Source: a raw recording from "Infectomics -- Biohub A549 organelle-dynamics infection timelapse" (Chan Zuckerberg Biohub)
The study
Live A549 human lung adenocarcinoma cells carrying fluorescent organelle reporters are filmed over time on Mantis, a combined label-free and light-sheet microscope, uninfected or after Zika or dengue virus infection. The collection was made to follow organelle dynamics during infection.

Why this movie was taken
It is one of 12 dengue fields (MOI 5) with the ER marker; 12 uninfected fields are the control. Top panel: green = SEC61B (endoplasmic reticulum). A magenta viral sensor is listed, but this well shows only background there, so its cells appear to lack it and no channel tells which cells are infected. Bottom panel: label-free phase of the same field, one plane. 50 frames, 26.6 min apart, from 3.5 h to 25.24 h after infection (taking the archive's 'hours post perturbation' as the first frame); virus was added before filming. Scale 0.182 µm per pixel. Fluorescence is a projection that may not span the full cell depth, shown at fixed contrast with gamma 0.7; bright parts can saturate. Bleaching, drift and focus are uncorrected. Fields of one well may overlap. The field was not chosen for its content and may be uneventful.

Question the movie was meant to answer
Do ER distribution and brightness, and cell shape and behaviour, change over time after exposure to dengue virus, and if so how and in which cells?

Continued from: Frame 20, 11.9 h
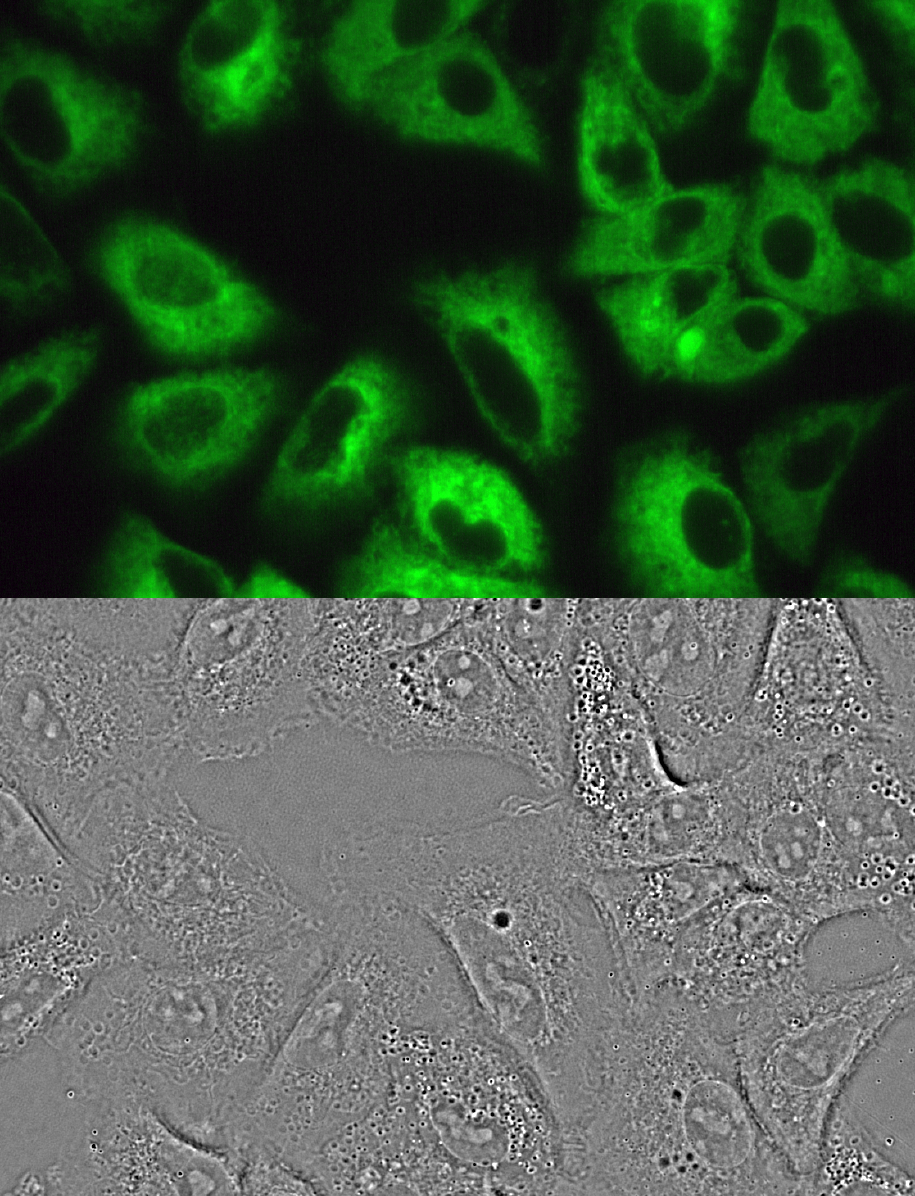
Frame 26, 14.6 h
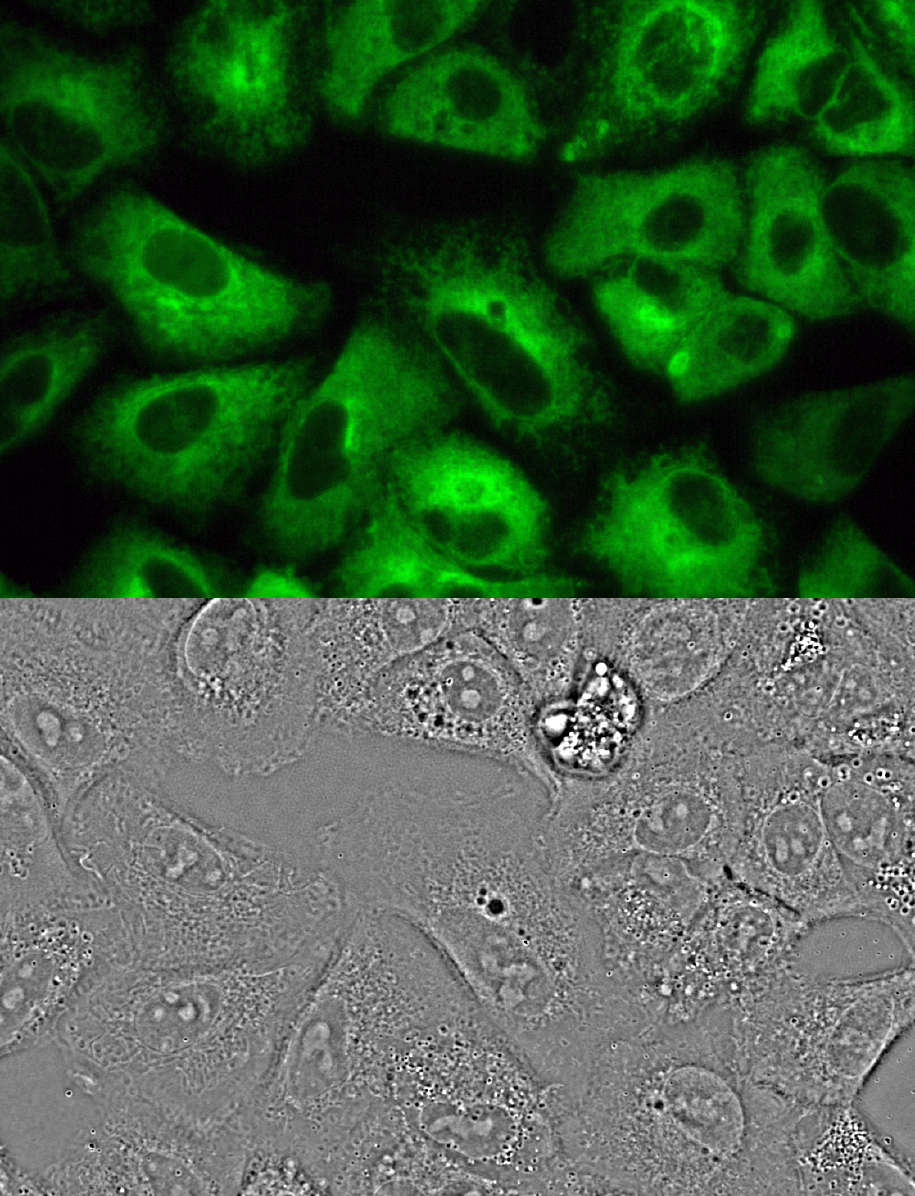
The granule-rich cell atop the right-hand cluster is dying, most likely by apoptosis. It stays narrow and attached through 12.8 h, then by 13.3 h collapses into a detached-looking ball of blebs, with SEC61B-marked ER broken into lobes. Caspase-driven actomyosin contraction typically causes such rapid blebbing. The blebs persist and never resolve into daughters, which argues against mitosis. Its SEC61B is mostly lost from view by 14.6 h, through leakage or because it lifted out of focus. The neighbour below spreads into the vacated space. This is the first death seen; a single, untyped cell cannot implicate dengue.

The upper-right cell divides quickly: it is round at 12.4 h, two daughters with SEC61B-rimmed nuclei at 12.8 h, and re-spread by 14.6 h, with ER folds apparently crossing one daughter's nucleus.

The earlier daughter's bright ER body elongates and shrinks, so it is not expanding progressively; division-related stacking and viral remodelling both remain possible. The upper-left gap-edge cell keeps its dense juxtanuclear ER through 14.6 h, long after its strand withdrew, so a passing retraction does not explain it. Other cells show no shared ER change.

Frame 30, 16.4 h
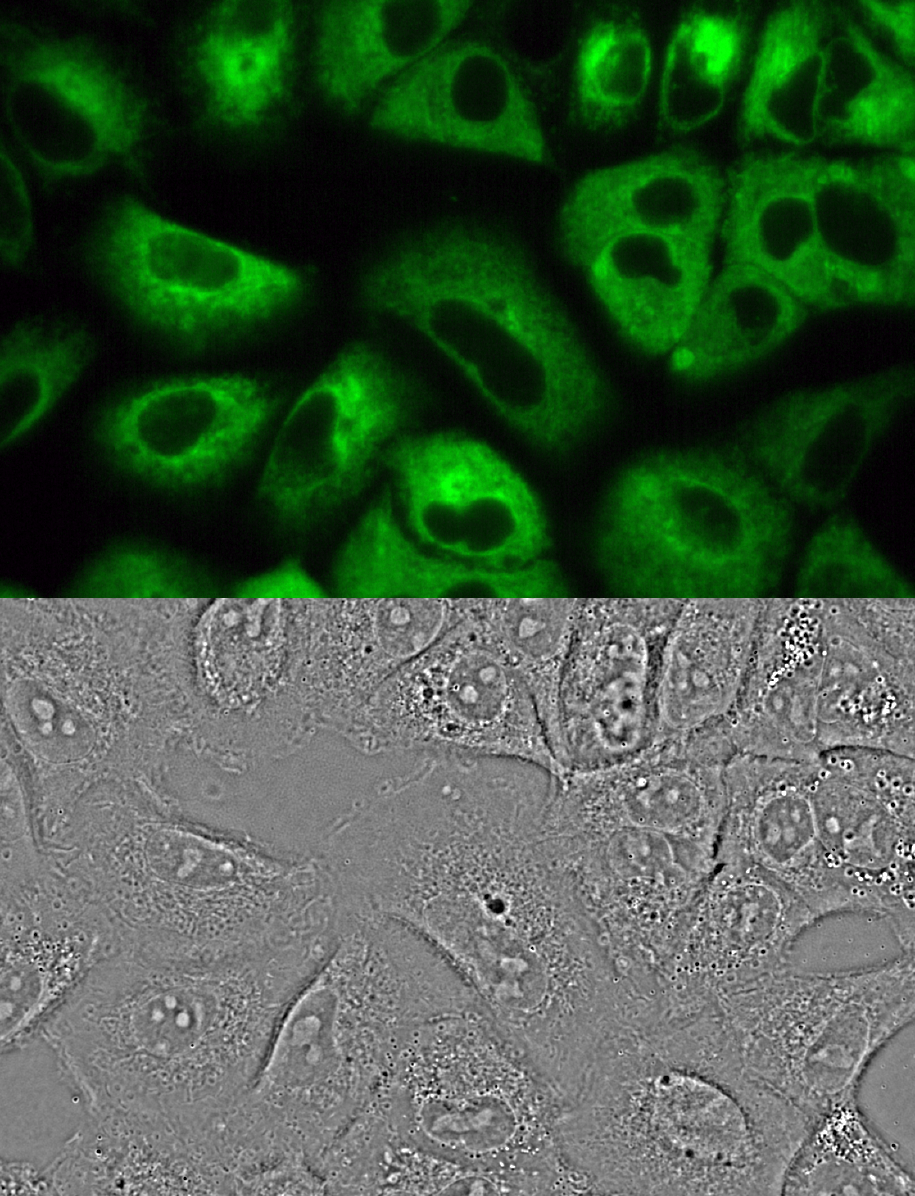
A third cell divides, and one of its daughters may be taking up the neighbouring corpse. The spread cell beside the dead one rounds by 15.0 h, with SEC61B surrounding an ER-poor centre, becomes two daughters by 15.5 h, and shows SEC61B-rimmed nuclei by 15.9 h. Both daughters then elongate, with ER massed beside their nuclei. The corpse's SEC61B is visible again at 15.0 h, so it had probably only lifted out of focus. It compacts into a sphere against one daughter, then disappears as round inclusions appear in that daughter's lower end. Engulfment is plausible, as epithelial cells can clear apoptotic neighbours, but detachment with overlying debris or new vacuoles would look similar.

The earlier daughter's bright ER body remains about 3–4 µm wide, and its cause is still open. Her sister's diffuse bright patch disperses by 15.9 h. The upper-left gap-edge cell keeps its dense juxtanuclear ER.

The central cell's ER becomes dimmer and smoother, though softened ER in the lower-right cell suggests focus contributes. The cell between the central and left-hand cells narrows, concentrating ER beside its nucleus, probably as it contracts. These gatherings differ in timing and form, so no shared dengue-like change emerges.

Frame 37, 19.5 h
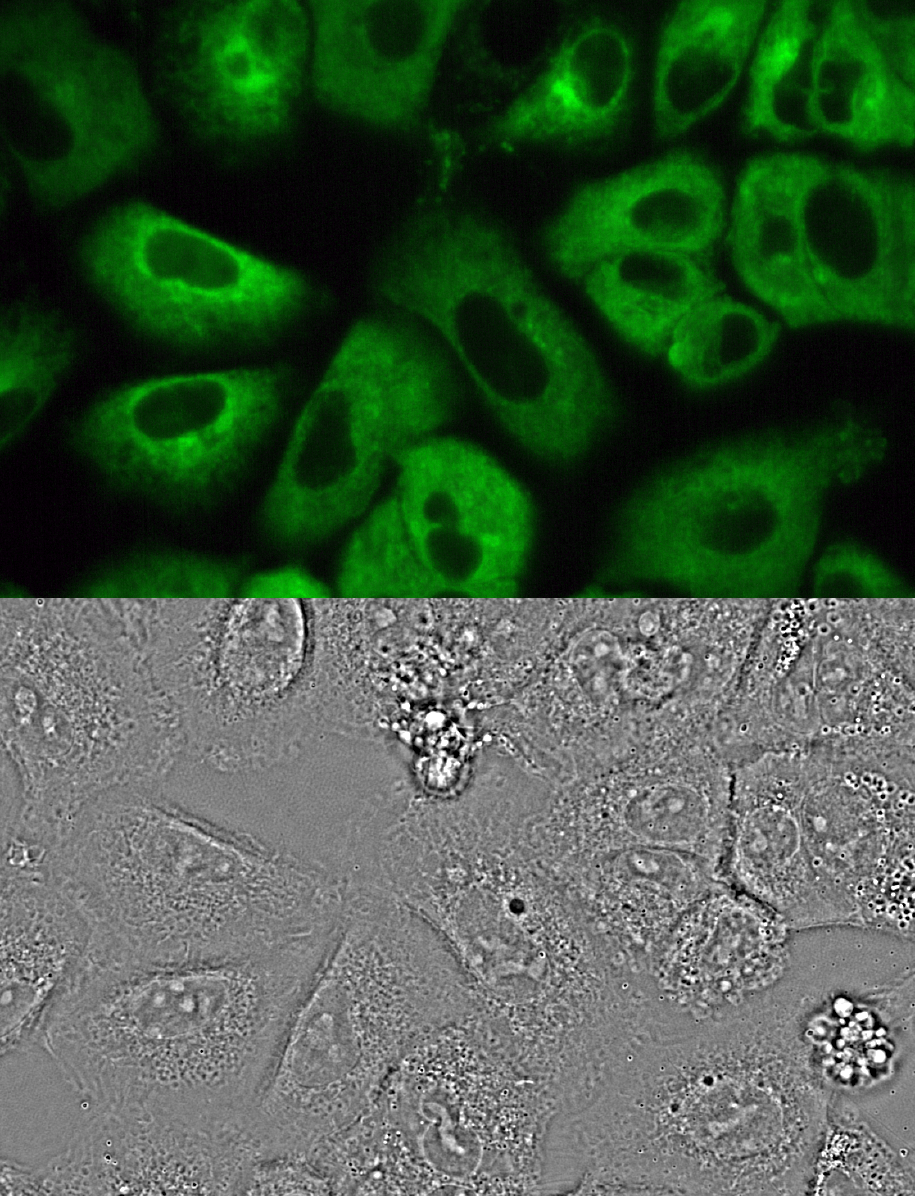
Two cells die in quick succession, and both deaths look apoptotic. The dim cell above the lower-right cell collapses into a blebbing ball by 16.8 h, and the vesicle-rich upper-middle cell follows by 17.3 h. Each was still spread one frame earlier, without obvious ER swelling or clustering. The upper-middle corpse swells a large, SEC61B-poor bleb by 17.7 h, then fragments into scattered ER puncta. Remains of the first corpse persist as a granular mass over and between the neighbouring daughters, consistent with uptake but also with debris lying on them. That makes three deaths since 13.3 h, whereas three uninfected fields lose no cell by this time, so dengue cytotoxicity is plausible.

Some survivors concentrate ER around their nuclei. In the upper-left gap-edge cell the dense ER now encircles a small ER-poor spot, possibly the Golgi region. In both left-hand cells ER just outside the nucleus becomes about twice as bright as in the periphery, from about 1.5-fold earlier. Flaviviruses can gather ER this way (PMC10754076), but some uninfected cells also have bright perinuclear ER.

The lower cell disperses its juxtanuclear ER, then forms compact SEC61B-bright bodies at 18.1–19.0 h that largely vanish by 19.5 h. It was not dividing, so division alone cannot explain such bodies. The earlier daughter's body likewise fades by 17.3 h and reappears by 19.5 h. The cell between the central and left-hand cells re-spreads its ER, supporting the earlier contraction reading.

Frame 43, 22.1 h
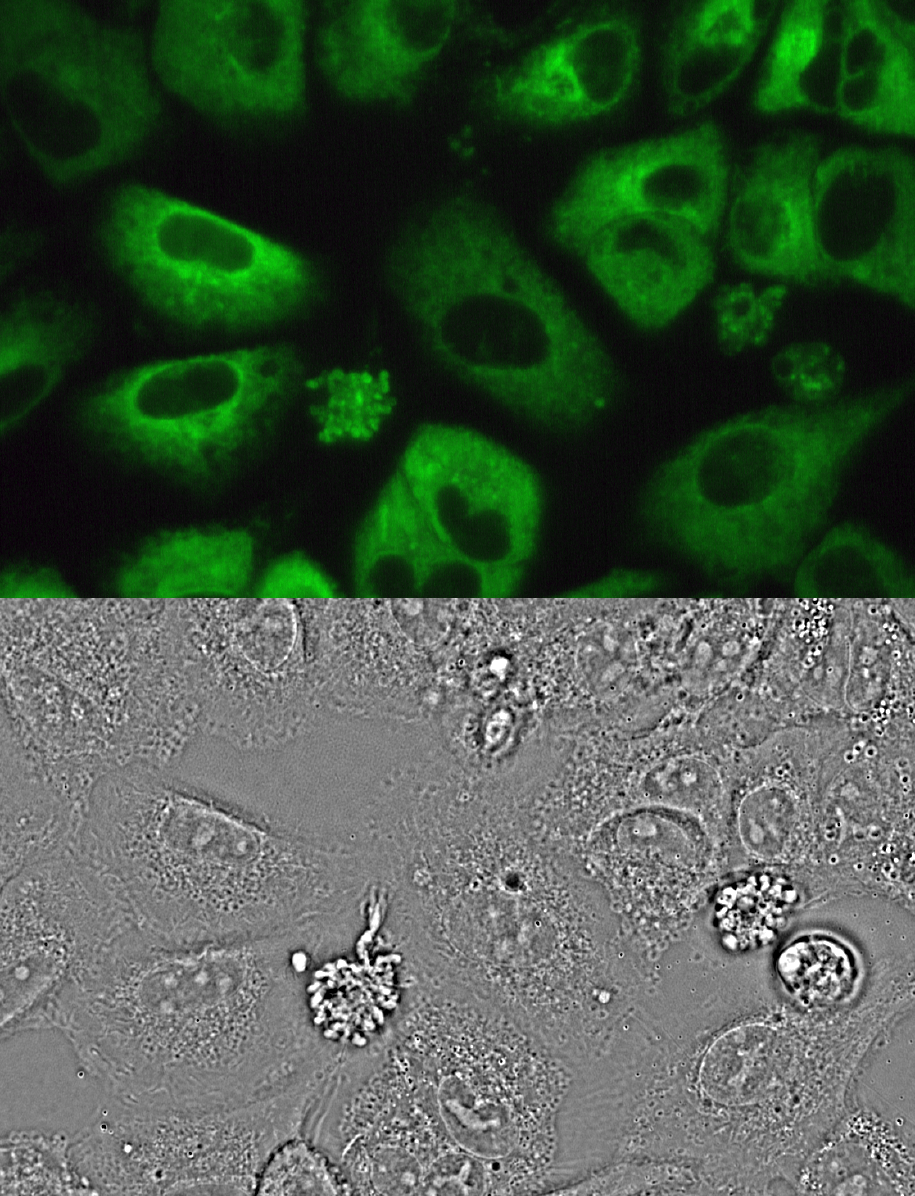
Two more cells die with apoptotic morphology, bringing the total to five. The cell between the central and left-hand cells is still spread at 20.8 h with a smooth ER and intact nuclear outline, yet by 21.2 h it is a blebbing ball. Its SEC61B then separates into beads, probably ER squeezed into blebs by actomyosin contraction. The daughter carrying the on-and-off bright ER body narrows, then collapses by 21.7 h. That body first appeared about 11 h before death, but it had faded and returned, and the other dying cells lacked one, so it is no reliable warning sign.

The upper-left gap-edge cell releases its dense juxtanuclear ER: it is still bright at 20.3 h but nearly even by 20.8–21.2 h, in a spread cell with an intact nucleus. About ten hours of gathering therefore ended without death, so such clustering can be reversible here.

The older corpse near the lower-right cell loses its blebs and becomes a smooth sphere by 20.4 h, possibly through secondary necrosis. The lower cell's bright ER bodies return at 19.9 h, coalesce, then fade by 22.1 h; its joined nuclear outlines favour one lobed nucleus over two. The left-hand cells keep bright perinuclear ER, but survivors share no single ER change. Deaths clustering late fit dengue cytotoxicity, although stress or imaging damage could contribute.

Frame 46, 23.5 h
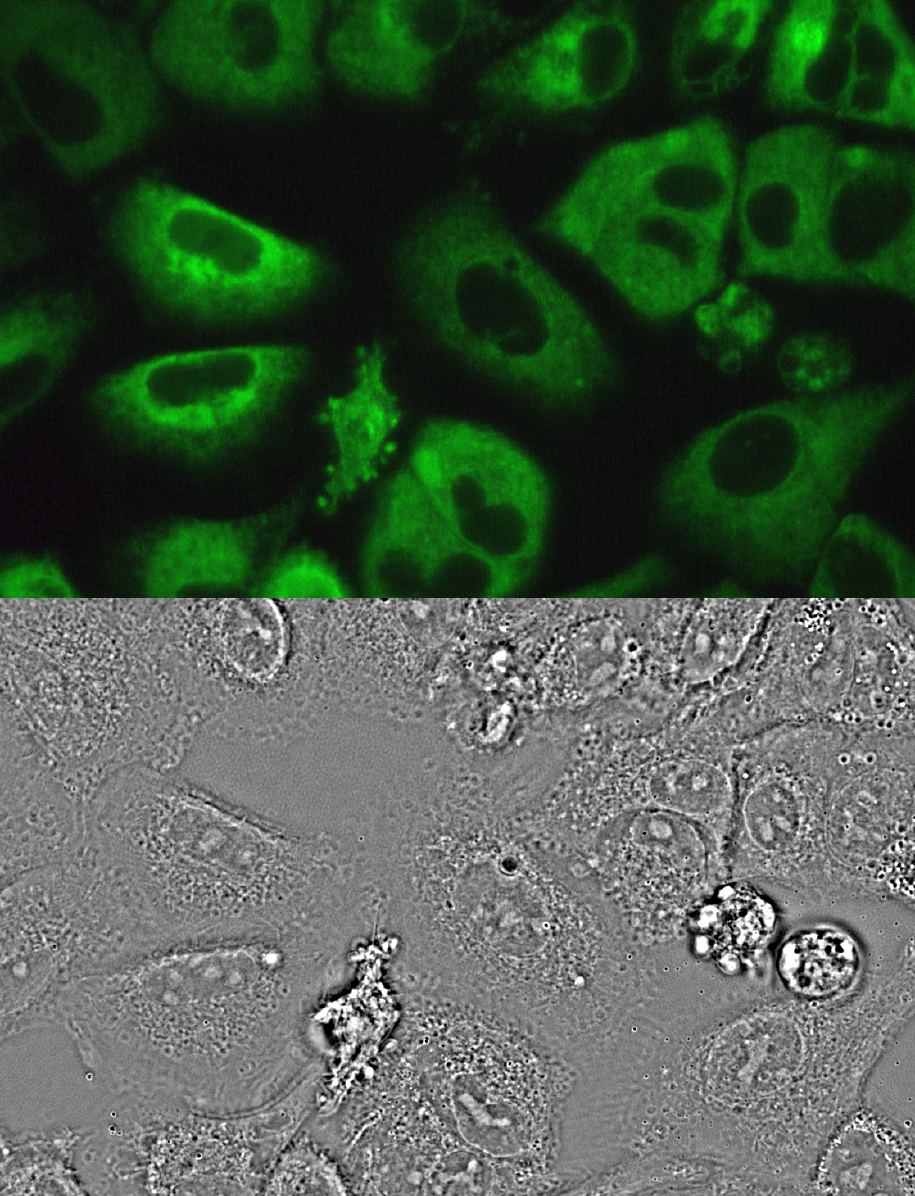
The blebbing cell between the left-hand and central cells still changes shape. It remains a compact ball of SEC61B-filled blebs through 23.0 h, then by 23.5 h stretches into an irregular spindle with beaded tips and more continuous ER in its middle. It may be re-extending along remaining adhesions, possibly a recovery from blebbing, though neighbours could be pulling a tethered corpse; renewed lamellae or collapse would decide.

The dead daughter progresses differently: her many small blebs coarsen into a few large ER-containing lobes, as expected when the cortex loses control. The smooth older corpse beside her barely changes.

The two left-hand cells, whose ER has been concentrated around the nucleus for hours, now form a brighter knot of SEC61B beneath it while their lamellae stay spread, so whole-cell contraction is not the explanation. Flaviviruses including dengue can draw ER into perinuclear clusters that grow and merge (PMC10754076), but ordinary ER repositioning fits too, and focus may explain the fainter periphery. The upper-left cell's earlier gathering dissolved, so persistence is not assured. The lower cell's compact ER patch reappears at 23.5 h. Most other neighbours show no matching change.

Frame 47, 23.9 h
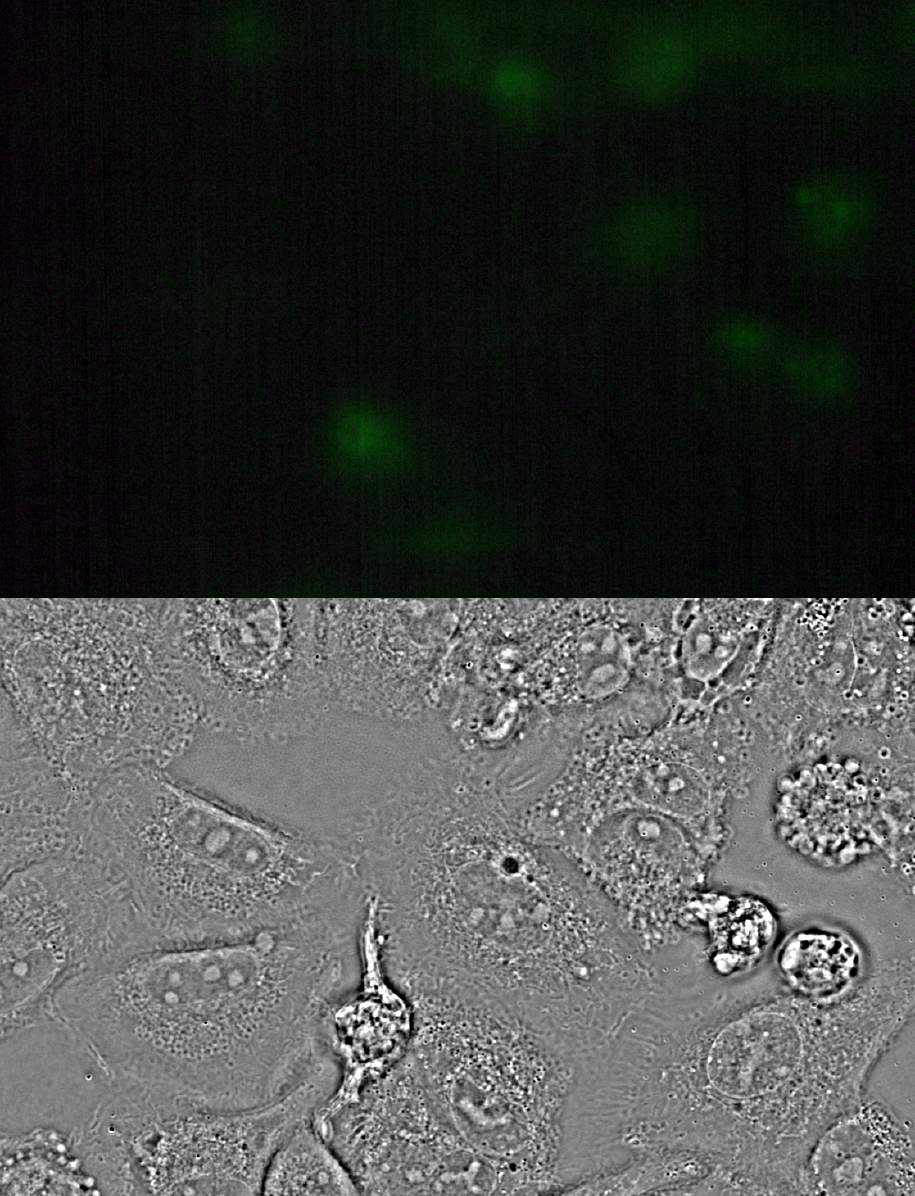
Another cell has collapsed with apoptotic morphology, while SEC61B can no longer be read. In the right-hand cluster, the cell bordering the central pair was spread with a clear nucleus at 23.5 h. It is now a ball of blebs beside newly exposed substrate, probably through caspase-driven actomyosin contraction. One frame cannot show that this is irreversible.

The field-wide SEC61B loss is almost certainly a focus or light-sheet failure, because phase still shows spread cells with intact nuclei and nucleoli. Blurred signal persists mainly at the rounded cells and corpses, as expected if the imaged plane now lies above the flat cells. Whether the left-hand cells' perinuclear ER gathering continues is therefore unknown.

The blebbing spindle rounds up again, leaving two thin processes. This weakens the recovery reading, though the new processes suggest that it is still contracting against remaining adhesions. A cell at the top of the right-hand cluster also narrows, leaving strands to its neighbours, so it may be stressed or simply retracting.

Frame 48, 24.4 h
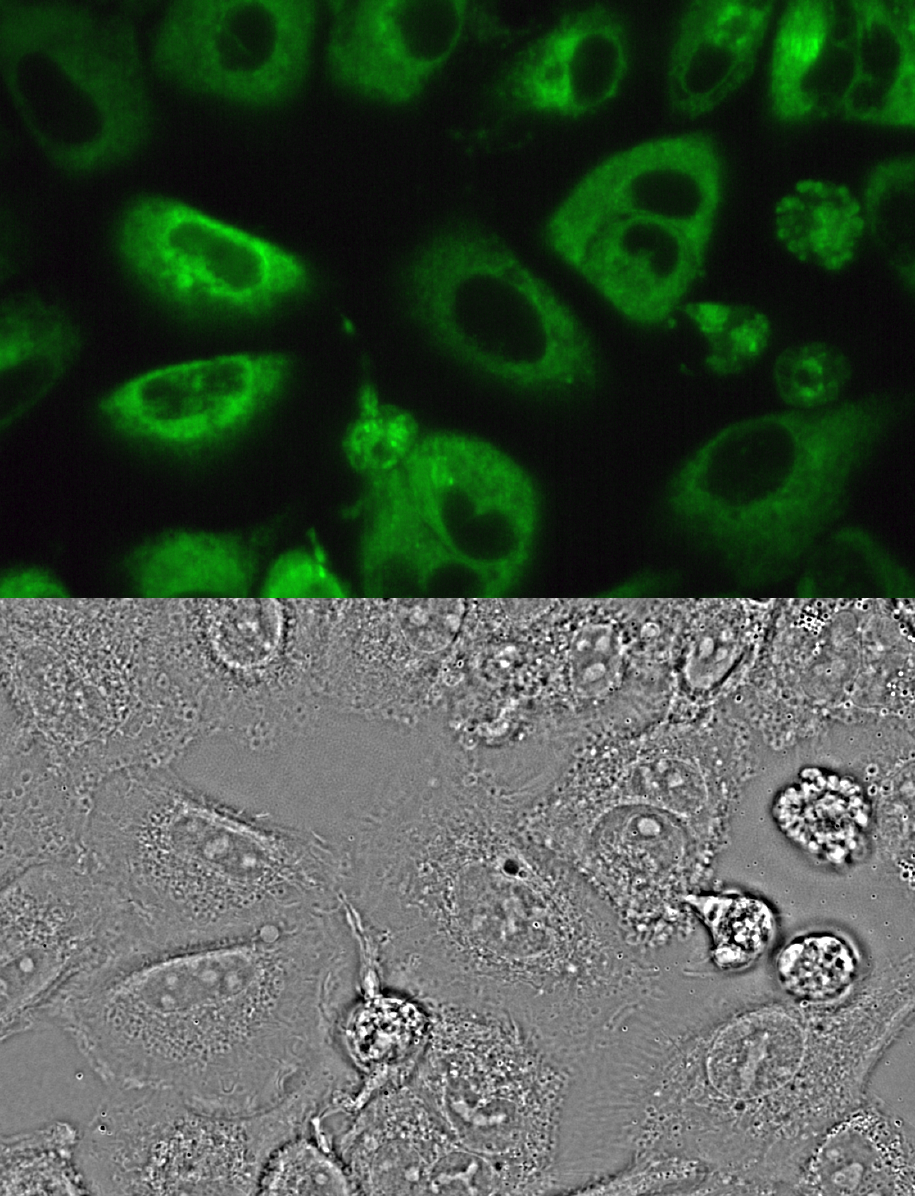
The living cells kept their ER through the blackout: SEC61B returns within one frame at ordinary brightness, with rimmed nuclei, confirming an optical failure. The signal now hugs the cell bodies and fades well inside lamellae that phase shows still spread, so the plane probably still sits high and the missing peripheral ER is not evidence of retraction.

The two left-hand cells remain bright around their nuclei, one with a knotted patch beneath it. Their gathering therefore persists, although a higher plane would exaggerate it, and most neighbours remain smoother.

The newly collapsed right-hand cell is still a ball of SEC61B-filled blebs, strengthening the apoptosis reading. The former spindle stays round, its ER clumped in the body and broken into beads along a thin process. This is probably a tether left by contraction and further weakens the recovery idea. The dead daughter keeps coarse ER lobes. The narrowed top-right cell retains an intact nucleus and surrounding ER, so retraction remains possible.

